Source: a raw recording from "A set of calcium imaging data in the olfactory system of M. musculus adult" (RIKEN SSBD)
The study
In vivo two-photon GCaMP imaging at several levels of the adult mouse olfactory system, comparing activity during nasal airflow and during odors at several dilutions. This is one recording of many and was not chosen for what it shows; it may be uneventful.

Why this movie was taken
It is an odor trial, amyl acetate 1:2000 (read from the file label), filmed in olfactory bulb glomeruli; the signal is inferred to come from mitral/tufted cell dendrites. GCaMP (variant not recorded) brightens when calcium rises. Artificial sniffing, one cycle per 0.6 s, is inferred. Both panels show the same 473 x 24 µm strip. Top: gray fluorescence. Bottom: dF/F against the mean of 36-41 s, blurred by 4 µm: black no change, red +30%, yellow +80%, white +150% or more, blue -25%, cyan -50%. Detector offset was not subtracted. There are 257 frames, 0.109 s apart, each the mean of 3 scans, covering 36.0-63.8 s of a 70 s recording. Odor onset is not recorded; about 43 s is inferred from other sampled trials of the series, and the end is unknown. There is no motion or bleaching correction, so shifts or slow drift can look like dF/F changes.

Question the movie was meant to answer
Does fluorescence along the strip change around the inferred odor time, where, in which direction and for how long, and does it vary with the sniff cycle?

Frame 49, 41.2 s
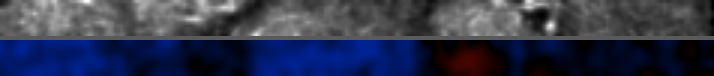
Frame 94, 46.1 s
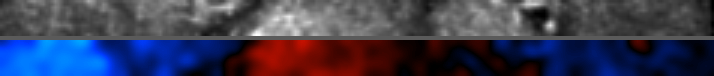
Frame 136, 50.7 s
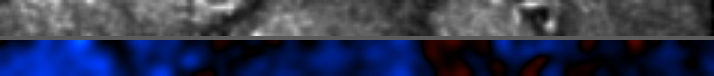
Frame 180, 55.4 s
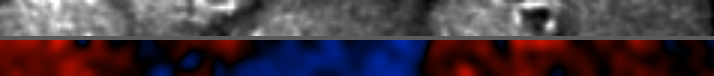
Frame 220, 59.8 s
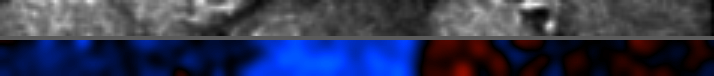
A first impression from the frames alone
Mid-strip pulse keeps moving earlier in the sniff after its excitation has faded. Earlier measurements put the mid-strip advance at about 0.13 s near 46 s and 0.18 s by 54 s. Over the same period the calcium level fell from about 20% above its mean to below it. The frames show the resulting antiphase: at 50.2, 52.6 and 55.0 s mid-strip is at or above its mean near the gap while the end glomerulus is deepest, and at 50.7 and 54.2 s mid-strip is low while the end glomerulus is shallower. If stronger drive alone made the cells fire sooner, the advance should shrink as excitation fades; it grows. Guess: mid-strip calcium sums an early component (perhaps tufted cells or direct sensory drive) and a later one (perhaps mitral cells, which in other work fire later in the sniff). Progressive inhibition of the late part would move the peak earlier without stronger input. A pulse truncated by growing feedback inhibition would look similar.

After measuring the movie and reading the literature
Odor-period sniff pulse drifts earlier as brightness fades
In one odor trial, the calcium pulse that one patch of mouse olfactory bulb shows at every sniff moved about a fifth of a second earlier and kept creeping earlier while the patch dimmed, either because an old air-driven pulse gave way to an earlier odor-driven one or because the pulse itself was re-timed.

The observation holds, for one territory in one trial. In 14 of 14 sniffs between 46.3 and 54.6 s the mid-strip calcium pulse comes more than 100 ms earlier than before odor, when 12 sniffs scatter by only 5 ms; the airflow control of the same strip has 0 of 14. The advance averages 166 ms in the first seven sniffs and 202 ms in the last seven, while mean brightness falls from about +8 to -14 %. Most of the change is over by 49-50 s. After 48.7 s only 5 of 9 steps are earlier and the slope is 5.0±2.3 ms/s, so late drift is weak.

The shown movie averages three scans, covers an excerpt, and is brightness-scaled. Sampling at 5.5 frames per sniff does not create the drift in simulation, and the same processing leaves the control and the end glomerulus without drift. Focus changes slightly but not in step with timing.

Two parts of the reader's argument need correcting. What fades is mean brightness; sniff-locked amplitude stays near 12-14 %, so fading excitation per sniff is not shown. And the late half is not simply cut off: foot, rise and fall all advance, by about 190-230 ms at the end.

Two explanations remain close. In the first, an earlier odor pulse of fixed timing joins an old sniff pulse that slowly shrinks, so the sum slides earlier. It is supported by an amplitude dip during the fastest change, deeper than 99 % of simulated smooth shifts, and by a neighbouring territory, almost without a baseline rhythm, that gains a weak, early odor pulse not drifting after 46.3 s. In the second, one pulse is truly re-timed. A calibrated waveform test leans that way, lying just outside the mixture range, and the neighbour also drifted in its first seconds. Splitting the signal into two fixed pulses always succeeds and depends on the timing assumed, so it proves nothing alone. I give replacement 42 % and re-timing 33 %.

Odor-evoked advance is known; the nearest paper opened shows about 60 ms in putative mitral cells, graded with firing (PMC7378796). What is left as new is a larger shift that continues for seconds under falling mean calcium. The likely source paper could not be read. Cell type, inhibition and airflow origin are untested; more odor trials and faster imaging of identified cells with the airflow trace would decide.

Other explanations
1. One intact pulse truly re-timed earlier over seconds, about 33 %. For: foot, rise and fall advance together; the calibrated waveform test lies inside its range and just outside the mixture's; the neighbour drifts early on. Against: the amplitude dip; the neighbour's fixed timing after 46.3 s.

2. Timing follows per-sniff drive, with mean brightness a poor readout of drive, about 15 %. For: sniff-locked amplitude holds while the mean falls; putative mitral cells fire earlier with stronger excitation (PMC7378796). Against: end-glomerulus suppression eases from -41 to -26 %, which does not suggest rising odor. Overlaps with rival 1.

3. Truncation of the late part of a fixed pulse (the reader's alternative), about 5 %. Against: the foot advances as much as the fall; width shrinks only about 38 ms.

4. Sampling, clock, motion or focus, about 5 %. Against: simulation, 0 of 14 in the control, non-drifting end glomerulus. Focus or tissue change is real (structure correlation down to 0.89), but it is lowest at 49 s and recovering by 54 s while timing is earliest at 52-54 s, and at 57.4 s it is 0.91 with only about 50 ms advance.

5. Timing set directly by slow level: rejected. At 57-60 s the level is lowest (-30 to -37 %) and the advance only 40-50 ms.

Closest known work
Nearest, PMC7378796 (opened): putative mitral cells advance firing during excitatory odors (268.6 to 206.7 ms after inhalation), graded with evoked rate; tufted cells stay fixed. Same: odor-evoked advance. Left as new: a larger shift (about 0.2 s, in calcium) that continues over several seconds while mean brightness falls; in one territory, one trial. No seconds-long drift in the parts read.

PMC8059884 (passages opened): glutamate input to mitral/tufted tufts facilitates, adapts or is suppressed over successive inhalations; latency differences between glomeruli reported as consistent. No progressive advance in the passages read.

PMC4672005 (passages opened): adaptation over seven sniffs resembles dilution, with small delays; opposite sign and far smaller.

PMC6597857 (passages opened): varied inhalation-linked latencies and suppression, also to clean air; low inhalation rate, no drift.

Iwata et al. 2017: not available.

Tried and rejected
- Pulse truncation: onset advances too.
- Slow level as the cause: dissociates after odor.
- Sampling and slow-level simulation: no bias.
- Mixture against shift: overlapping windows favoured the mixture (408 against 482 and 576), but are not independent; non-overlapping sums favoured the shift (250 against 233 and 224), and calibration agreed with the shift at noise 2.6 %. At noise 2.0 % real -27, mixture -8 to +90, shift -90 to -21.
- Fixed-timing decomposition: depends on the assumed early timing.
- Far-right region: weak (2-4 %), noisy, late; its slope -7.4±3.3 ms/s over 46.3-54.4 s is not interpreted.
- Left part of the neighbour alone: slope +10.6±4.2 ms/s over 46.3-54.4 s but -46±10 ms/s over 44.3-49.3 s, so faint and unstable.
- Free-frequency fit of 1.735 Hz at 44-47 s in mid-strip is the slide itself, not a clock change.

